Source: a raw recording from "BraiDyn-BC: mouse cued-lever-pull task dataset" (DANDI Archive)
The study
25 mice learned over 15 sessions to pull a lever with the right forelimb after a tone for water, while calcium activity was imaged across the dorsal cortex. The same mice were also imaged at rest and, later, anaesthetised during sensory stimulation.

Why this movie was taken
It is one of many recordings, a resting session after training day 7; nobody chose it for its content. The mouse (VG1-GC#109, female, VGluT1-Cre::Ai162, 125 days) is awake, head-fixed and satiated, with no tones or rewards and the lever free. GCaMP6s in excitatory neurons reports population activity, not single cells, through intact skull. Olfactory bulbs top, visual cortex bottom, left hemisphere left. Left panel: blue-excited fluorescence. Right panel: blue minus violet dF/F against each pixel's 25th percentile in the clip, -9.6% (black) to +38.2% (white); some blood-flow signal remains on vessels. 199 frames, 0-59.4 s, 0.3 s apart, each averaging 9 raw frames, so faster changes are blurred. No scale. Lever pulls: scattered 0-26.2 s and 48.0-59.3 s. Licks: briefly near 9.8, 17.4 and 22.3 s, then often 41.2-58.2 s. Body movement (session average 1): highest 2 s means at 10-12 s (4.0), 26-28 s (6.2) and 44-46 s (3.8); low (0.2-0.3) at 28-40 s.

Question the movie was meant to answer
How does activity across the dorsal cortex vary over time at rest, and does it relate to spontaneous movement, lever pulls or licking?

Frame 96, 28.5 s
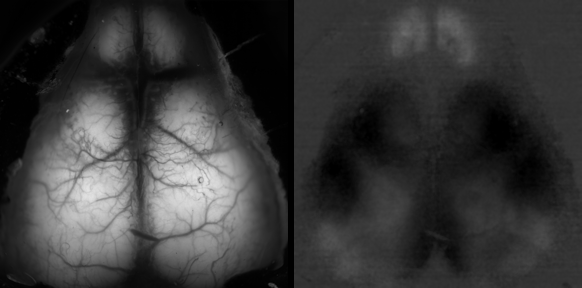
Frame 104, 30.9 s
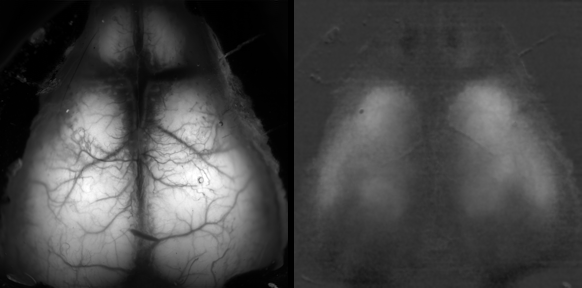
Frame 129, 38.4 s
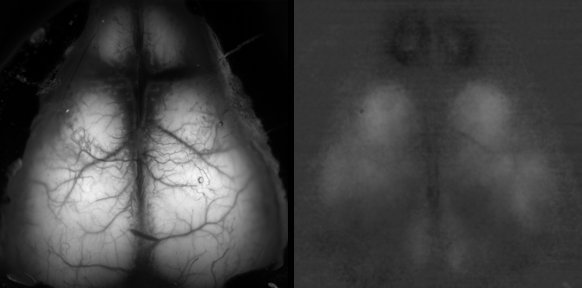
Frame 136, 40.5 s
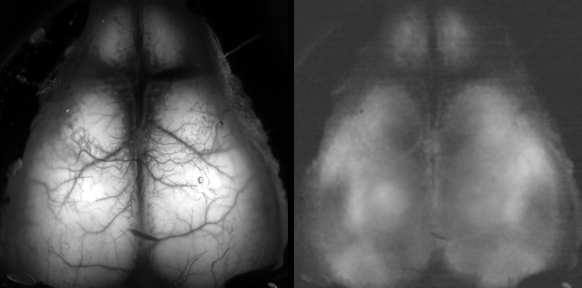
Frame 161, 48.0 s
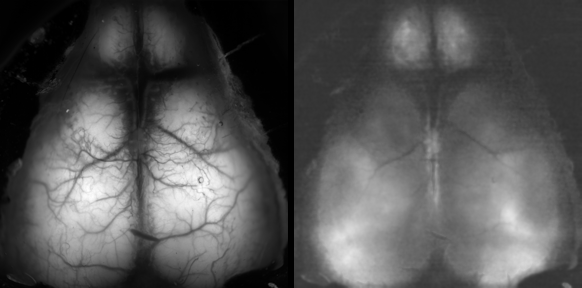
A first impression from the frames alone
Medial frontal and lateral somatosensory nodes are active together in quiet and are left out together when the cortex ignites. Seen: at 33.9-36.0 s, with the mouse almost still, medial frontal zones and discrete lateral foci are the main active areas on both sides. At 40.5 s both places are relatively low while neighbouring cortex is strongly active, and at 42.3 s a low medial frontal oval remains, clearest on the left. The two also fire together at 7.5 and 15.6 s and lag together at 20.7 s. The notes treat the lateral patch and the medial frontal lag separately. Established: whisker somatosensory and medial frontal whisker motor cortex are connected and coactivate in mice. Inference: this may be one two-node whisker sensorimotor network that opposes the broad aroused state. The pairing is imperfect: at about 27 s a small medial motor zone rises while the lateral patch stays low, and at 21.3 s the lateral patch jumps while the medial strip stays low.

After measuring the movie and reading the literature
Lateral touch and frontal patches co-activate at rest
In a resting mouse, a patch of side cortex near the whisker area and a spot in the frontal motor cortex brighten together on both sides, a known cortical partnership, but when activity surges across the cortex both are left behind in only 8 of 33 surges counted in five movies.

What fails first. The claim that a lateral somatosensory patch and a medial frontal zone are left out together when the cortex ignites is true of 3 of 8 ignitions in this movie and 8 of 33 across five awake movies. At the cited ignition both rise, only less than their surroundings. They then part: by 42.3 s the right lateral patch exceeds the cortex mean while the medial zone stays well below it. Nor is their coupling a feature of quiet: in 4 of 4 other awake movies it is stronger during movement.

What holds. Between movements the two places brighten together on both sides. At 35.4 s they reach about 7-9% dF/F against a cortex mean of 2.3%, with the strip between them slightly negative, and this is visible without any regression. In quiet frames the lateral patch correlates 0.60 with the medial zone and -0.04 with the anterolateral frontal zone once the global signal is removed. When the frontal spot is chosen in one half of a clip and tested in the other, 9 of 10 halves pass with the global signal removed, and 7 of 10 with four neighbouring areas removed too (this mouse 5 of 6, two other mice 2 of 4). Adverse results remain: removing global signal and parietal hub alone leaves 0.14, and fixed regions fail the strict test in both other mice. The strong statement is therefore confined to this mouse.

What opposes movement is mainly frontal cortex as a whole, against parietal cortex. The lateral patch joins that pattern only in this mouse.

What is untested. Whisker identity, whisking and the connection causing the pairing. In one other, anaesthetised mouse whisker-pad vibration evokes a left lateral spot, with medial frontal spots in one of two trials. The lateral spot, roughly registered, falls about 1.3 mm from the patch, and a seed there gives another network. The patch may be lateral barrel field, S2 or nose cortex.

Could processing make this? Averaging nine raw frames can make sequential events look simultaneous, the 25th-percentile baseline affects absolute values, and global regression biases correlations. None easily produces bilateral area-shaped foci in unregressed frames; residual blood flow cannot be fully excluded without the violet channel.

Nearest opened paper: PMC4909937, where barrel seeds in awake GCaMP mice show 'expected' motor connectivity, supported by PMC5328594 and PMC11469677; arousal effects on barrel cortex are in PMC5883328. The source text read does not report the pairing. Verdict: known connectivity, well seen, merged by the first reader with a separate arousal pattern.

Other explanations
1. One two-node network that specifically opposes arousal (first reader): about 5%. For: in this mouse both nodes fall relative to the mean with movement (medial +2.9 to -7.0, lateral +1.6 to -1.7), and 3 of 8 ignitions fit. Against: 8 of 33 ignitions overall; absolute lateral activity rises with movement (2.6 to 10.0); anterolateral frontal cortex opposes as strongly (+5.6 to -6.7) without being part of the pair.

2. Pairing created by global-mean subtraction, or by a shared contrast with the parietal hub: about 12% as the whole explanation. For: removing global plus the parietal hub leaves 0.14; strict control fails with fixed ROIs in 2 of 2 other mice and in 3 of 10 held-out halves. Against: both foci are visible without regression at frames 117-121; 0.43 remains in quiet once the anterior areas are included too; 7 of 10 held-out halves pass.

3. Residual blood flow, motion, bleaching or display processing: about 3%. For: violet channel not supplied, vessels visible. Against: area-shaped bilateral foci, changes within 0.3-0.6 s, mean fluorescence 73.5 to 74.1. Not fully excluded.

Anatomical sub-question, whichever explanation holds: the patch could be S2 or nose/mouth cortex rather than barrel field, about 35%.

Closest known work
NEAREST OPENED: PMC4909937, awake head-fixed GCaMP6 mice; barrel-cortex seeds give 'expected' long-distance connectivity to motor areas. Same: barrel-motor pairing. Differs: no quiet/moving split or ignition count in the passages read.
PMC5328594 (opened): spike-triggered map of a single barrel neuron shows barrel and motor cortex of both hemispheres (that example anaesthetised). Same: bilateral motif. Differs: method, state.
PMC5883328 (opened): running hyperpolarises barrel cortex while limb sensorimotor and auditory cortex depolarise. Same: barrel cortex departs from neighbours with movement. Differs: voltage; here lateral calcium rises in absolute terms.
PMC11469677 (opened): whisker S1 and S2 project to motor cortex with a mirrored map, confirmed with optogenetics and wide-field imaging. Same: anatomical basis. Differs: evoked.
PMC6608481 (Vanni and Murphy 2014): could not be opened; title only, from the source paper's reference list; probably closer still, from memory.
LEFT AS NEW: only the ignition count and the split of the two nodes in one clip, neither of which generalises.

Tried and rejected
'Left out together' as a rule: 8 of 33 ignitions. Quiet-specific coupling: 0 of 4 other awake movies. Broad frontal gradient as sole cause: disfavoured in this mouse by focal maps and 5 of 6 held-out strict tests; not excluded in the other two mice (2 of 4). Match to the whisker-evoked spot: not established. Fixed ROIs in other mice gave -0.11 and -0.02; held-out selection improved this only in part, so my first draft's suspicion of ROI misplacement explains part of the failure. Limits: roughly one-minute clips; circular shifts on concatenated frames are approximate; many frontal positions were tried in training halves, which is why only held-out values are used; 0.3 s frames (9 raw averaged) could hide order or leads between nodes and make sequential events look simultaneous.

